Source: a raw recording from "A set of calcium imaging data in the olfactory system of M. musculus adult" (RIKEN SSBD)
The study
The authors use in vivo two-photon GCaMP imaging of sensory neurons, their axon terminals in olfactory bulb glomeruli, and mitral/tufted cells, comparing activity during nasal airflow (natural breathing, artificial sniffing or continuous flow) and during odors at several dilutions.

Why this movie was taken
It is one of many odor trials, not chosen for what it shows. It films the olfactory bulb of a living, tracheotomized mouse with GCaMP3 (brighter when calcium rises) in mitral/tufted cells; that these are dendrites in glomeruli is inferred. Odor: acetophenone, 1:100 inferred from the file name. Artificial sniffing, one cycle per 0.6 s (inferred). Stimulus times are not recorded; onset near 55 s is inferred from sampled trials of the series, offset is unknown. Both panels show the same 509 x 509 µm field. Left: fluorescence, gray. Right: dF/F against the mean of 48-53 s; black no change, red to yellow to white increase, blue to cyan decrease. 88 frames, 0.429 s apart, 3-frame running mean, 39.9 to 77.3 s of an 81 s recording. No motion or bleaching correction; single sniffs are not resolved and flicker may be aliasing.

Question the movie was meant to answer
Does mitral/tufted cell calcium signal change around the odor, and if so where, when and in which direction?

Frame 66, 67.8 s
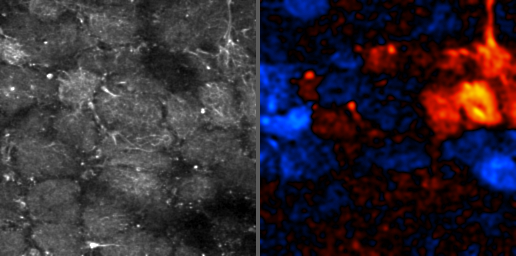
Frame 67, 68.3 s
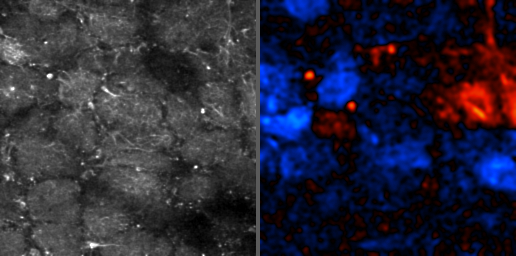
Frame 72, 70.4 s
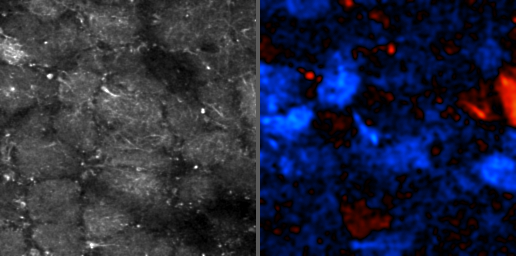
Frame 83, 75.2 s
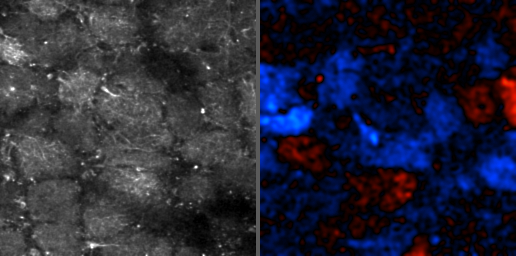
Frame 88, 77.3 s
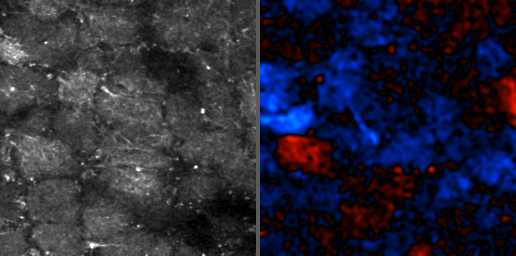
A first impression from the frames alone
A late rebound, about 7 s after odor drive ends, in a glomerulus that had been suppressed. Frames: this glomerulus is below reference for much of the odor period, nears reference around 74 s and is clearly raised across its whole territory at 75.2-77.3 s, with branching dendrites brightening in raw fluorescence, while its neighbour stays low across a sharp border. The earlier notes report a similar late rise in a second acetophenone trial. Inference: post-inhibitory rebound, recovery of adapted sensory axons beyond their resting drive, or slow disinhibition. The several-second delay is long for simple membrane rebound and points to a slow network or sensory process.

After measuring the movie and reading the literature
Silenced smell relay brightens seconds after odor ends
In two of two trials in one mouse's olfactory bulb, one glomerulus flashed on at odor onset, stayed below its resting level for the rest of the odor, then rose well above rest about 6 to 7 seconds after most odor-driven signals collapsed; the cause is untested.

What caused the late rise cannot be tested with these files: there is no blank trial, no other duration or dilution, and no record of odor or sensory input. What is seen is firmer. In 2 of 2 trials one glomerulus goes up, down and up again.

In trial 2 it brightens by 31% at odor onset, sinks to about 9% below rest while odor persists, and dips to -14% after the driven glomeruli collapse near 67.4 s. It starts to climb at 72.6 s, crosses rest at 74.3 s and ends at +20 to +24%. Trial 3 repeats this: +37%, -14%, -18%, then +42% and still rising at the last frame. Crossing rest takes 6.0-6.9 s from the inferred offset. The first reader missed the onset flash.

The rise fills the glomerulus and changes sign within about 8 um at its border; dendrites brighten in the raw images. Lateral shifts are negligible, the surround stays below reference, and three reference windows give the same size. Averaging and excerpting cannot create it, though the film ends before its peak. A small focus change is not formally excluded, since some landmarks dim after the odor, but would not readily give one sharply bounded bright territory (inference).

It is not a general rule. With 50 automatic territories, only 1 of 7 flash-then-suppressed territories in trial 2, and 2 of 6 in trial 3, rise above +0.10; a coarser split gives 0 of 5 and 2 of 4. A second glomerulus overshoots in trial 3 but not in trial 2.

I favour slow sensory input, at about 40%: receptors recovering from saturation or adaptation, or residual odor falling back into an exciting range. The flash fits, as does the right-edge glomerulus that stays above rest, and suppressed mitral/tufted calcium usually accompanies suppressed glutamate input. Several measurements go against it. Most flash-then-suppressed territories do not rebound; 16 of 22 and 17 of 23 driven territories fall below reference after the odor; and onset and late change maps agree only moderately. Slow bulbar disinhibition or rebound remains a serious rival, at about 30%. Against it are the absence of a step at offset, the 4-5 s wait, and deeper-suppressed neighbours that stay down.

The nearest paper I opened, PMC3578271, reports offset responses and rebound in juxtaglomerular neurons; mitral off-responses are also known. What remains new is the 6-7 s delay across one mitral/tufted territory, in one field, one odor and two trials. The source paper could not be read and may plot this trial. I score it as a new case of a known kind.

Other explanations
1. Bulbar post-inhibitory rebound or slow disinhibition, about 30%. For: it follows suppression; suppressed territories supply 1 of 4 late-raised territories in trial 2 and 2 of 4 in trial 3. Against: no step at offset (a further dip), a 4-5 s wait, and more deeply suppressed neighbours do not rebound before the film ends.
2. Recovery and overshoot of airflow-driven resting input without residual odor, about 18%. For: some driven glomeruli recover, one to about +0.1; 2 of 22 and 2 of 23 driven territories end above +0.10. Against: larger and local here. Overlaps with the favoured account.
3. Spontaneous, state-related or clock-time event such as an airflow change, about 9%. For: no blank trial; both trials share the same clock. Against: pre-odor SD 0.011-0.013, local, repeated.
4. Motion, focus, bleaching or display scaling, about 3%. Against: shifts within 0.05 px, sharp border, anatomy outside the ROI correlates 0.93 with pre-odor in the late frames. A small axial shift is not formally excluded: that correlation was 0.98 before odor and 0.84-0.91 during odor and trough, and bright spots dimmed to 0.81-0.91 after odor, though calcium change also affects both.

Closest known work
Nearest: PMC3578271 (opened by passages): juxtaglomerular neurons with offset responses whose latency follows odor duration, and rebound firing in 4 of 7 inhibited neurons. Same: activity above rest after odor-driven inhibition. Differs: inhibited cells rapidly resume firing; juxtaglomerular cells, not a whole mitral/tufted glomerular territory. What is left as new: a delay of 6-7 s, across one mitral/tufted territory, after flash and suppression, seen in 2 of 2 trials.
PMC8059884 (opened by passages): suppressive and biphasic glutamate and mitral/tufted calcium signals (biphasic in 3.5% of pairs). No late overshoot in the passages read.
PMC4219419 (opened by passages): mitral cells occasionally show off-responses; none in almost 1000 external tufted cell-odor pairs. Cell bodies, not territories.
PMC11908152 (opened by passages): nearly half of mitral/tufted glomeruli rise then fall with increasing concentration, acetophenone included. Bears on mechanism; no match for rebound or offset.
PMC4585128 (opened by passages): responses reduced for minutes after a 30-s odor, attributed to the periphery; no match for rebound.
PMC5719977 and PMC8127944 (opened by passages): adaptation to backgrounds; a remark that tufted cells can rebound after inhibition.

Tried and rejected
Drift: none measurable. Spill from the surround: the ring stays below reference in both trials. Pre-odor fluctuations as a null: too small. Choice of reference window: no material effect. Averaging: the 3-frame mean blurs timing by about one frame (0.4 s) and cannot create a rise lasting several seconds; the spatial blur (4 um on dF/F, light on gray) cannot create a territory tens of um wide. I measured the decoded gray panel, whose display contrast, gamma inversion and unsubtracted offset make percentages approximate. The excerpt starts at 39.9 s and ends at 77.3 s, so it cannot create the rise but hides its peak and any later rebound in other glomeruli. Single optical plane, no projection.
A general rule that suppressed tissue rebounds is rejected: 15 of 137 and 45 of 115 blocks; territory counts in a check. An exact repeat of the onset change map is not supported. Dependence on odor duration, blanks and other odors could not be tested.

